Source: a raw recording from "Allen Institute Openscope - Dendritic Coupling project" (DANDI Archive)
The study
Awake head-fixed mice, free to run on a wheel, watch Gabor-patch sequences or natural movies whose learned patterns are sometimes violated, while two depths of a visual area are imaged at once. The collection was made to test whether coupling between apical dendrites and somata depends on how well input matches predictions.

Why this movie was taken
It is one recording of many, not chosen for its content and possibly uneventful. Male mouse, 161 days, Cux2-CreERT2;Camk2a-tTA;Ai93; anteromedial visual area (AM). Two-photon GCaMP6f in layer 2/3 pyramidal neurons brightens with calcium rises. Left: nominal 64 µm, aimed at apical dendrites (may include upper somata). Right: nominal 180 µm, aimed at cell bodies. Bright cells can ghost at the same spot in the other panel. Gabor sequences throughout (four 0.3 s images, 0.3 s blank, every 1.5 s); violating sequences 7.8–12.0 and 27.3–33.0 s. Running speed is listed as 0 throughout. 160 frames, 0–50.17 s, about 0.31 s apart, each averaging three raw frames (9.5 Hz), so single images are barely resolved. Motion-corrected and denoised by the authors; fixed contrast set separately per panel, gamma 0.7, trimmed and shrunk. Scale not recorded; orientation may be rotated or mirrored.

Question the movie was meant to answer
Which structures in each plane change brightness, when, and is there any relation between planes or to regular and violating sequences?

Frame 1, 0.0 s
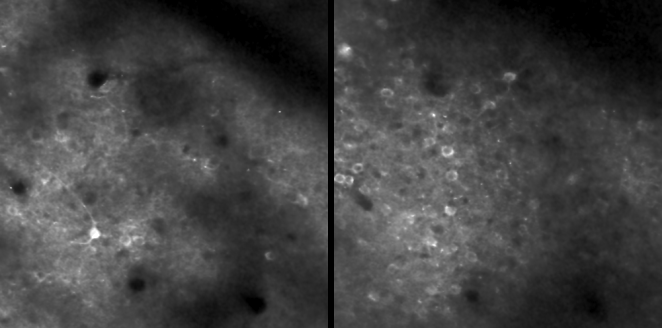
Layer 2/3 pyramidal neurons of area AM, a higher visual area, are being watched at two depths. Each cell body sends an apical dendrite toward the surface. In cortex generally, basal and perisomatic dendrites receive much of the feedforward drive, while apical tufts receive much of the long-range feedback, a plausible route for predictions. Spikes open voltage-gated calcium channels, and NMDA receptors and dendritic spikes add local calcium entry; GCaMP6f reports these rises within a fraction of a second and fades over several hundred milliseconds. The experiment asks whether dendrite–soma coupling changes when a learned Gabor sequence is violated.

At this moment the regular sequence is running and the mouse is listed as stationary. The deeper plane holds many ring-shaped somata, as expected when GCaMP fills cytoplasm but is excluded from the nucleus, scattered among dimmer cells and neuropil. The shallow plane is mostly a felt of fine processes, with one bright soma extending thin dendrites, so it is not purely dendritic. Dark round or elongated gaps in both planes are probably blood vessels, or their shadows. One frame cannot separate activity from high expression: the solidly bright shallow cell may be firing, or may simply carry abundant indicator with elevated resting calcium.

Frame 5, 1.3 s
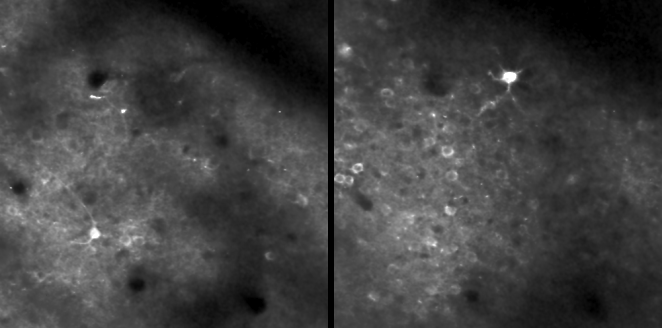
One deeper-plane pyramidal neuron has just fired strongly, probably in a burst of spikes: its soma brightens slightly by 0.9 s, then jumps by 1.3 s, filling its former ring and revealing several proximal dendrites. Backpropagating spikes probably opened calcium channels along these branches, although synaptic calcium entry could contribute.

At the same time, two short processes near a vessel in the shallow plane light up. They are displaced from the soma, so they are not its same-position ghost. One of the neuron's dendrites heads roughly toward them, making them candidate apical branches of the same cell, but one coincidence cannot prove this or show which compartment led.

Firing is sparse and staggered: another deep soma peaks at 0.6 s, then fades by 1.3 s as calcium is cleared, while most neighbours barely change. The bright shallow soma stays steady, favouring high expression or sustained calcium over a discrete transient. All this occurs during regular sequences, so firing needs no violation.

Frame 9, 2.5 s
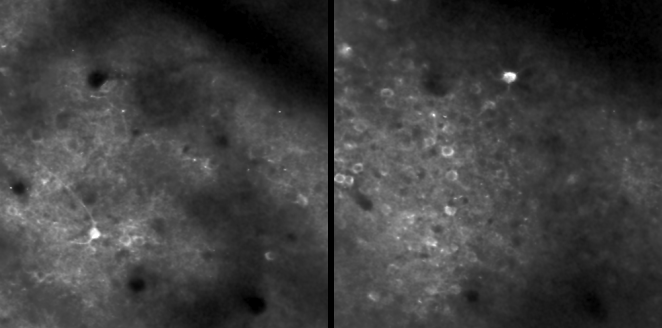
The neuron that fired is now clearing its calcium, and its branches recover before its soma. Soma and dendrites stay bright through 1.6 s, so spiking may have continued briefly. By 1.9 s most fine dendrites have faded, while the soma dims slowly and is still bright at 2.5 s. Thin branches have more membrane per volume, so pumps and exchangers probably empty them faster, though clipped soma brightness hides its early decay.

The two shallow processes follow the dendrites: bright at 1.6 s, weaker by 1.9 s, nearly baseline by 2.5 s. This shared time course strengthens the case that they belong to the same cell, without proving it. A faint shallow signal directly over the soma is weaker evidence, since it could be a ghost.

A small, partly ring-shaped body beside the lower dendrite persists as the branch fades, so part of that apparent dendrite is probably a neighbouring cell. Most other somata remain steady.

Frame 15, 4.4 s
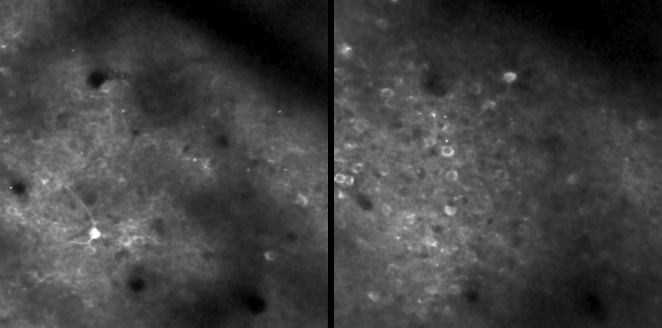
The strongly firing deep neuron is still returning to rest, with no sign of a second burst. Its soma stays very bright through about 3.2 s, then dims steadily until its ring starts to re-emerge at 4.4 s, about three seconds after the peak. This is slow for GCaMP6f after a few spikes. A large calcium load, indicator buffering or some continued spiking could each prolong it. Its candidate shallow branches remain near baseline, so the two planes show no renewed coupled event.

A much smaller deep structure, a point just beside a ring-shaped soma, brightens at 4.1 s and remains visible at 4.4 s while that soma hardly changes. It is probably a dendrite in cross-section or a bouton, and its parent cell is unknown.

The bright shallow soma and its dendrites stay steady, again favouring high expression or sustained calcium. The interval spans more than one regular sequence cycle, yet no population-wide response appears, though brief or weak responses could be missed.

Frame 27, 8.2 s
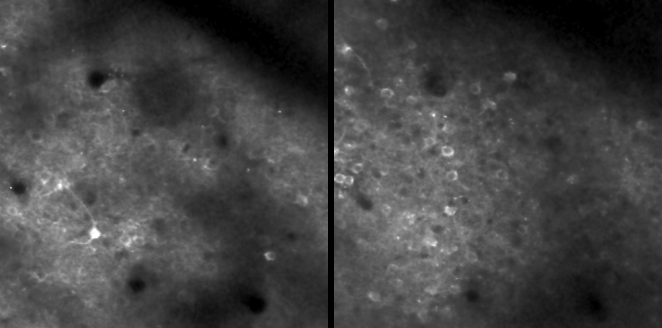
A local calcium rise is developing in the shallow plane where the long dendrite of the bright soma meets another process. That process is faintly clearer by 6.3 s, and the meeting point brightens sharply at 8.2 s together with the process leading away from it, while the soma and its long dendrite do not change. This points to synaptic or regenerative calcium entry in the other process, probably a different neuron's dendrite, rather than in the bright soma's branch. The violating sequence began at 7.8 s, but one event cannot establish a link, and the weak earlier brightening preceded it.

In the deep plane, three separate compact bodies, probably somata, brighten together from 7.6 s and peak at 7.9 s. The clearest, below the edge neuron, also fired at 0.6 s during a regular sequence. Their rise starts too early to be a clear response to the violation. A soma near the field edge reveals a thin dendrite from about 6.3 s, clear by 7.6 s, so that cell is probably also becoming active. A small shallow soma peaks at 6.9 s and falls by 7.6 s.

The earlier firing neuron has regained its ring and is dim, completing its recovery without another burst. No population-wide response to the violation is visible yet.

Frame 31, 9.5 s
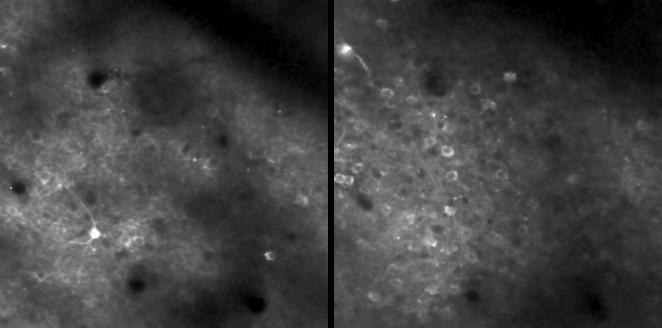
The deep pyramidal neuron at the field edge is now in a strong second phase of activity: its soma and thin dendrite change little until 8.5 s, brighten slightly at 8.8 s, then sharply by 9.2 s and stay high at 9.5 s. Soma and branch rise together, which fits additional spikes backpropagating into the dendrite, although synaptic calcium entry could add to it. No new shallow process clearly lights up with it, but its apical branch may lie outside the field. This stronger phase falls within the violating sequences, yet its weaker start came before them, so a link remains unproven.

The shallow meeting point peaks at 8.5 s, then clears its calcium and is close to baseline by 9.5 s. The process leading away from it fades with it. The bright soma's long dendrite dims only as much as the whole plane, about 3–4%, so it took no visible part, and a separate crossing process remains the better reading. The small deep soma below the edge neuron also fades, so activity stays sparse and staggered.

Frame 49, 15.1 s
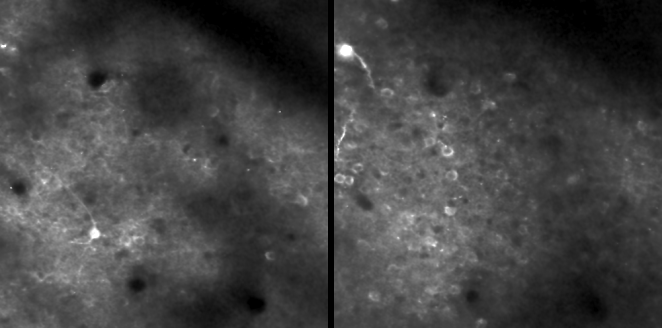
The deep edge neuron is firing in repeated bouts. Within the violating sequences its soma and thin dendrite surge at 10.4 s and peak at 10.7 s; the soma then dims through 14.5 s and brightens strongly with its dendrite again at 15.1 s, fitting renewed spiking and backpropagation. The violation ended at 12.0 s, so the neuron's return in regular sequences weakens a violation-specific reading. A second deep dendrite below it lights up with both bouts, at 10.7 and 15.1 s, so it is probably another branch of this neuron, though it could belong to a co-active cell.

Two shallow spots almost over the soma also rise at 10.4 s and peak at 10.7 s. The outer one was near baseline at 9.5 s, when the soma was only slightly dimmer, so it is hard to explain as a proportional ghost and may be an apical branch. The inner one lies directly over the soma and is more doubtful.

Elsewhere in the shallow plane, a long dendrite beside a vessel is faint at 12.0 s, vivid at 12.3 s and nearly gone by 13.3 s, suggesting a backpropagating or dendritic spike. A deep soma almost beneath it peaks at 12.0 s, making it a candidate parent, but that soma also brightened at 0.3 s without this dendrite.

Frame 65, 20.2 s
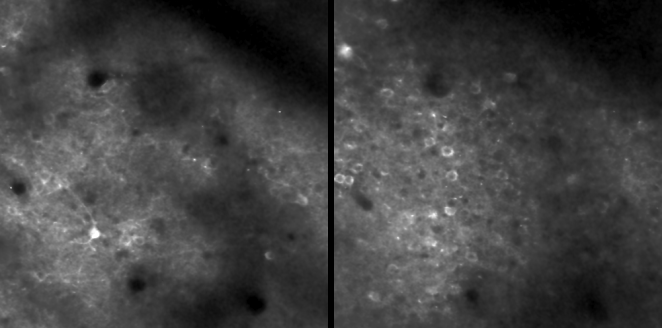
The deep edge neuron's bout peaks at 15.5 s, and it spends the rest of this interval clearing its calcium. Its dendrite weakens from 15.8 s and has lost more than half its rise by 16.1 s, while the soma stays saturated, then shrinks steadily to a smaller, hazy glow at 20.2 s without another surge. A multi-second somatic decline again suggests a heavy calcium load or tapering spikes.

The second deep dendrite rises and peaks with the first but fades sooner, being close to baseline by 16.1 s. Shared onsets with different recoveries fit two branches of one neuron that differ in calcium entry or clearance.

The two shallow spots now separate. The outer one falls with the dendrites and is at baseline by 17.0 s although the soma is still saturated, which favours a real branch. The inner one declines slowly with the soma and could be a ghost; a faint copy of the deep dendrite appears in the shallow plane at 15.5 s, so some crosstalk is present.

The shallow meeting point that flared at 8.2–8.5 s brightens again at 19.9 s, again without a change in the bright soma. This repeat, in regular sequences, weakens a violation link. No population-wide response is visible.

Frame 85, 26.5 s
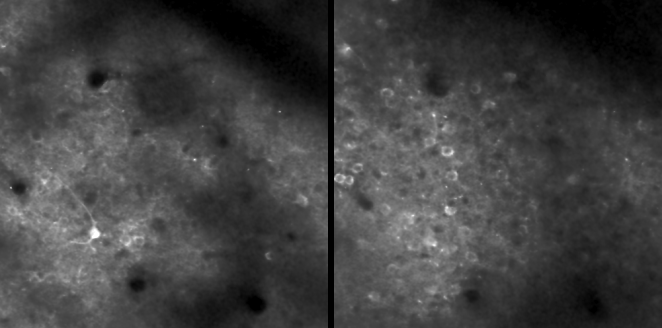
The shallow plane produces brief, local calcium events while the regular sequence continues. Beside the bright shallow soma, short processes light up at 21.1 s. A more compact neighbouring patch flares at 22.4 s, and both are gone by 23.3 s. The soma shows no matching change, though clipping could hide one. These are probably dendritic branches crossing the plane, brightened by backpropagating spikes or local synaptic or regenerative entry; part of the compact patch could be a small soma. A distant, lacy process also brightens at 22.4 s, perhaps by coincidence or from the same tree. Neither has an obvious same-position deep partner, which argues against ghosts.

In the deep plane, a cell far from the edge neuron brightens at 21.1 s and has faded by 22.4 s, when a separate small spot brightens. The edge neuron keeps clearing its calcium without another surge. Firing remains sparse before the next violation begins at 27.3 s, and the neuropil in both planes stays within its usual frame-to-frame variation, so there is no sign of a general change in activity.

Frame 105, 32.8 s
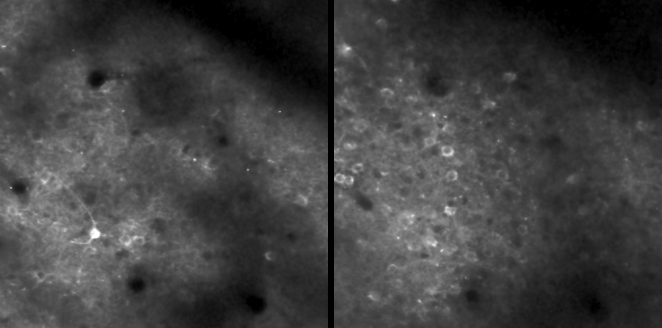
The second violating sequences, from 27.3 s, pass without a visible population-wide response, and layer 2/3 firing stays sparse. The two planes do share one event. At 31.2–31.6 s two shallow dendritic segments below the bright shallow soma brighten, and a compact deep spot, displaced from them, brightens in the same frames; all have nearly faded by 32.2 s. The offset argues against a ghost, so these may be branch and trunk of one neuron, carrying a backpropagating or dendritic spike, though two co-active cells are possible.

The clearest somatic event is a deep cell that flares at 30.0 s and is back near baseline by 30.9 s, fitting a few spikes. Above the vessel a small, lobed structure stands out at 29.7 s and is gone by 30.6 s, probably part of another pyramidal neuron that shows only when active.

The deep edge neuron, which surged during the first violation, stays near its low level, with its thin dendrite faint. That further weakens a violation-specific reading. The bright shallow soma and its own dendrites remain steady. One shared event within a violation cannot show that the violation caused it.

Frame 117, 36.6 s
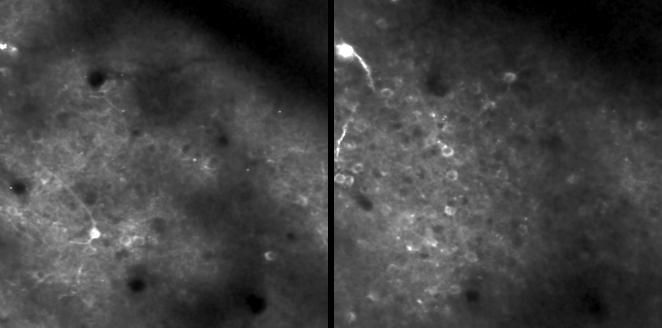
The deep edge neuron becomes active again, first weakly and then in a strong burst. Its soma and thin dendrite begin to rise at 33.1 s, just after the violation ended at 33.0 s, and brighten together at 33.4 s. The dendrite recedes by 34.1 s, while the soma falls only partly and stays raised until 36.0 s. Both climb again at 36.3 s, and by 36.6 s the soma is saturated and the dendrite vivid, fitting a spike burst that backpropagates into the branch. The strong burst comes over three seconds after the violation, so it offers little support for a violation response.

The second deep dendrite brightens at both moments, again favouring one neuron. The shallow spots almost over the soma rise only slightly at 33.4 s but flare with the strong burst. Apical branches may need repeated spikes to load visibly with calcium, although the inner spot could be a ghost.

Elsewhere in the shallow plane, a branched process lights up at 34.1 s, peaks at 34.4 s and is fading by 34.7 s. A deep soma beneath the gap between its branches rises and falls in the same frames, a candidate parent from a single coincidence. The deep soma that flared at 30.0 s fires again at 36.3 s.

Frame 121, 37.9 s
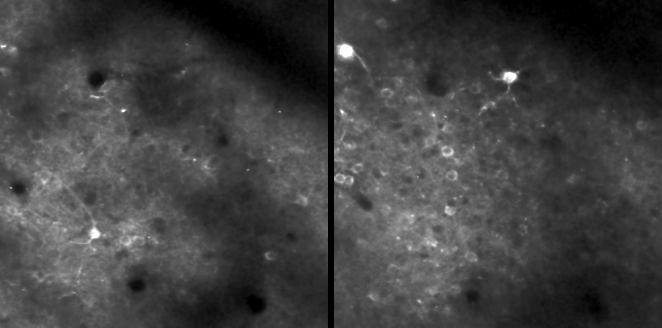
The deep pyramidal neuron that fired near the start appears to burst again, and its candidate shallow branches respond with it. Its soma keeps its ring through 37.5 s, when a lower dendrite is slightly clearer, then jumps to a filled, bright body with several dendrites at 37.9 s, fitting backpropagating spikes. The same two short processes beside the shallow vessel brighten markedly at 37.9 s. This second pairing, away from the soma's ghost position, makes shared identity considerably more likely, though sampling cannot order soma and branch. A faint shallow streak close to the soma's position is more ambiguous.

The deep edge neuron is clearing calcium: its soma shrinks but stays saturated, its dendrite fades gradually, and the second deep dendrite again fades sooner, largely by 37.5 s. The outer shallow spot dims too. A short process beside a ring-shaped deep soma rose with the edge neuron's burst at 36.6 s, as it had at 15.5 s, and fades alongside its dendrites while that ring persists. It may be a distant branch of the edge neuron or part of a co-active cell.

Regular sequences are running, so this coupled burst needs no violation.

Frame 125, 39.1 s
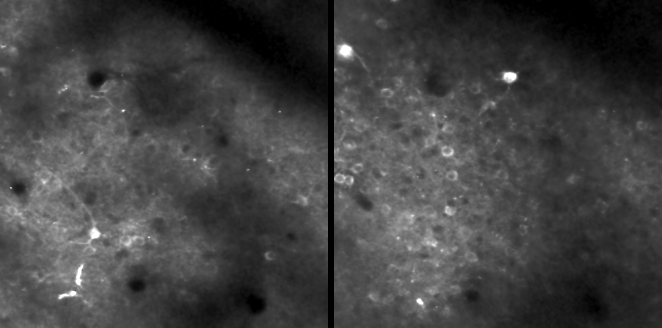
The trunk-and-branch pair that brightened weakly at 31.2 s is now strongly active in both planes. The two shallow dendritic segments below the bright shallow soma, faint through 38.2 s, light up together by 38.5 s, strengthen by 38.8 s and stay high at 39.1 s. The compact deep spot, close to but not directly beneath them, climbs over the same frames. It had also risen modestly around 36.9 s with no clear shallow response, as if weaker activity did not load the branches. It is probably their apical trunk in cross-section, with the parent soma deeper than the imaged plane, although a small soma is possible. Faint copies of the segments appear directly beneath them in the deep plane at 38.8 s; these are the likely ghosts, and the displaced spot is distinct from them. A spike burst backpropagating into the branches, or a dendritic spike spreading through them, could explain this, but the sampling cannot show where it began. The bright shallow soma stays steady, so it is probably not the parent.

The previously coupled deep neuron is clearing calcium: its dendrites and candidate shallow branches fade while its soma stays bright. A lacy shallow process near those branches brightens by 38.8–39.1 s, too late to be clearly part of that burst. Regular sequences continue.

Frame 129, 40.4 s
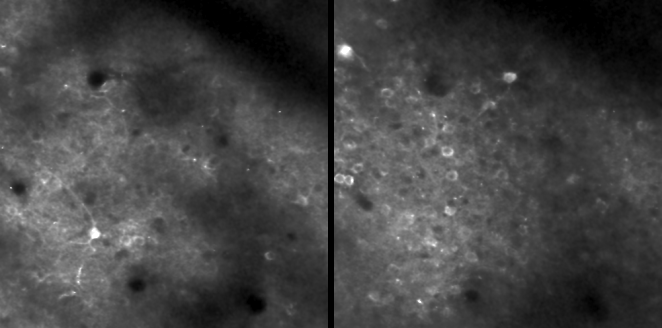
The active trunk-and-branch pair is clearing its calcium, and its shallow branches recover before the deep spot. The two segments are still bright at 39.4 s, fade from 39.8 s and are dim by 40.4 s, leaving brighter points where the branch is probably thicker or turns through the plane. The deep spot shrinks but is still clearly bright at 40.4 s. That order fits a thicker trunk or a small soma holding calcium longer than thin branches; in layer 5 of awake visual cortex, dendritic transients are likewise faster than somatic ones (PMC6974354).

A third candidate pair now appears. The lacy shallow process has largely faded by 39.8 s, but one bright point at its end keeps rising to 40.1 s. A compact deep spot beside the round vessel, displaced from that point, rises at 39.4 s and peaks at 39.8 s, and both are falling by 40.4 s. Two cuts through one oblique dendrite could do this, as could two co-active cells.

The other coupled deep neuron has mostly recovered from its burst: its soma dims from 39.8 s and its ring starts to re-emerge by 40.4 s. The edge neuron's dendrite weakens while its soma stays clipped, and the bright shallow soma remains steady. Regular sequences continue.

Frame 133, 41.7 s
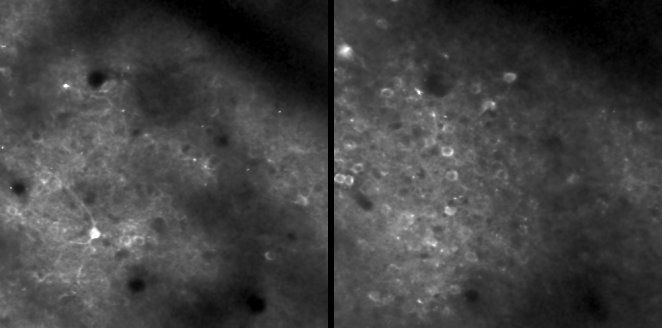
The third candidate trunk-and-branch pair becomes active again, more strongly than a second earlier. In the deep plane, the compact spot beside the round vessel brightens again at 41.3 s and is vivid by 41.7 s. The shallow point on the same side of what is probably the same vessel rises over the same two frames. Their repeated shared rise, and the clear offset between them, argue against chance and against a ghost; they could be one oblique apical dendrite cut at two depths, carrying a backpropagating or dendritic spike. Two co-active cells remain possible. A smaller deep spot across the vessel also appears, perhaps a related branch.

The small deep body beside the previously coupled neuron's lower dendrite brightens with its own short process at 41.7 s, while that neuron's soma keeps dimming. This supports it being a separate neighbour. A nearby ring-shaped soma brightens briefly at 40.7 s and fades by 41.3 s, fitting a few spikes. The edge neuron keeps clearing calcium, its dendrite almost gone. These sparse events occur during regular sequences.

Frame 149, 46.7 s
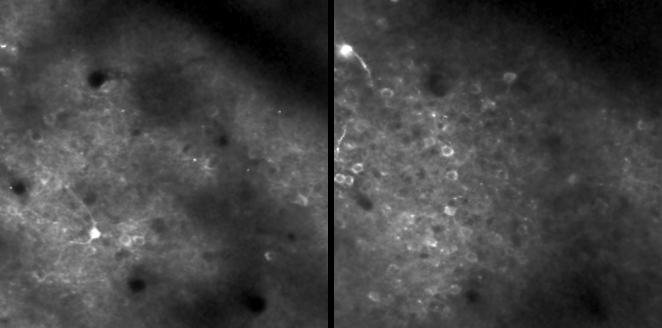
Two deep pyramidal neurons fire in succession, and they clear calcium at very different speeds. A ring-shaped soma above a pair of touching rings, the cell that fired at 0.6 s, is at baseline at 45.1 s. It fills by 45.4 s, is vivid with several dendrites through 45.8 s, and by 46.7 s is a ring again. This fits a brief spike burst with fast clearance, unlike the multi-second recoveries seen earlier. The only shallow response is a faint ring at exactly the same position, probably a ghost, so no shallow partner is evident.

The edge neuron's dendrite becomes faintly clearer from 44.2 s, then its soma and dendrite brighten strongly at 46.7 s. The second deep dendrite follows again, further favouring one parent neuron. The shallow spots near the soma also return. Because another saturated soma has just left a same-position signal, the inner spot, lying over the edge soma, cannot be trusted as a branch; the outer spot, displaced and following the dendrites, is the better candidate.

The third candidate pair fades together, mostly by 42.6 s and gone by 43.2 s, strengthening their link. Regular sequences are running throughout.

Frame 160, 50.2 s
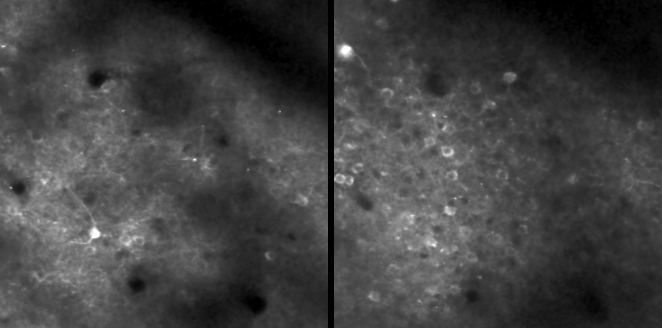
The deep edge neuron finishes another burst, and its thin branches again recover before its soma. Soma, dendrite and second deep dendrite peak together at 47.0 s. By 48.0 s the second dendrite has almost vanished and the first is weak, while the soma stays saturated until about 48 s and bright to the end. This repeated pairing favours one neuron whose branches clear calcium at different rates.

The coupled deep neuron beyond the round vessel also fires, rising at 47.6 s, dipping, then peaking at 48.9 s, fitting two small spike groups. Its soma stays well below the level of its bursts at 1.3 and 37.9 s, and its candidate shallow branches show no clear response. Weak firing may not reach them: in layer 5 of visual cortex about 40% of somatic events fade before the tuft, whereas few tuft events lack a somatic one (PMC6974354). One other deep soma brightens at 47.3 s and is dim by 48.0 s.

In the shallow plane, the branched process seen at 34.4 s lights up again at 47.6 s, but its candidate deep soma stays silent, weakening that pairing.

Across this recording, activity stays sparse and cell-specific. Several deep–shallow pairings recur or rise and fall together, mostly during regular sequences; no consistent violation response is visible, but two violation periods cannot exclude one.

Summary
Layer 2/3 pyramidal neurons in AM receive inputs on basal and apical dendrites. Spikes and dendritic regenerative events admit calcium, which GCaMP6f reports; pumps and exchangers then clear it. Here a few neurons fired separately while most somata and neuropil changed little. One deep neuron burst at 1.3 s and again at 37.9 s, filling its ring-shaped soma and proximal dendrites. The same two displaced shallow processes brightened both times, probably its apical branches; when it fired more weakly at 47.6 and 48.9 s they did not clearly respond. A deep edge neuron began brightening at about 6–8 s, surged at 9.2, 10.7 and 15.5 s, then again at 36.6 and 47.0 s, its soma staying bright for seconds after its branches faded. Two other candidate trunk-and-branch pairs rose together across planes, one at 31.2–31.9 and 38.5–40.4 s, the other at 39.4–40.7 and 41.3–43.2 s. Shallow dendrites also had brief events with no evident or no consistent deep partner, as at 8.2, 12.3, 22.4 and 34.4 s. The brightest shallow soma stayed steady, probably from high expression or sustained calcium, although clipping could hide changes.

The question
The movie answers this partly. Scattered deep somata and dendrites, and shallow branches and small somata, change at the times above. A between-plane relation is best supported by the repeated pairing at 1.3 and 37.9 s and by the two trunk-and-branch pairs, each seen twice and displaced from ghost positions. Of the two shallow spots near the edge neuron, the outer follows its dendrites and is probably a branch; the inner follows the soma and could be a ghost. Sampling cannot show whether soma or dendrite led, or prove shared identity.

No consistent relation to sequence type appears. The edge neuron surged during the first violation (9.2 and 10.7 s) but stayed near its low level in the second, rising again only as it ended, and most paired events fell in regular sequences, with one at 31.2 s in a violation. Onsets of brightening were no more frequent in violations (about 1.4 per second in each plane in the first, 0.5–0.7 in the second) than outside (about 1.2 shallow, 1.7 deep). Two violation periods, coarse sampling and no trial averaging leave weak responses untested.

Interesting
First, thin dendrites recover before their somata (1.9–2.5 s; 48.0 s). Their higher surface-to-volume ratio could speed extrusion, or spikes late in a bout could fail to invade them. Slower somatic kinetics are also reported in layer 5 of awake visual cortex (PMC6974354). I am fairly confident of the difference, less so of the cause, because clipping hides early somatic decay. Unclipped traces with simultaneous somatic recording would test it.

Second, recovery differs greatly between somata: one returned from filled to ring-shaped within about a second (45.8–46.7 s), while others took several seconds. Spike number, indicator level or buffering could explain this. The difference is clear, its cause uncertain; evoking matched spike trains in each cell would separate these.

Third, coupling seems to depend on event size: the neuron whose branches lit up in its strong bursts fired weakly at 47.6 and 48.9 s without them. In layer 5 about 40% of somatic events fade before the tuft (PMC6974354), and weak backpropagation could do the same here, or weak branch signals could be lost in the neuropil. Confidence is moderate to low, from one cell. Somatic recording with faster imaging of the same branches would show how many spikes are needed.

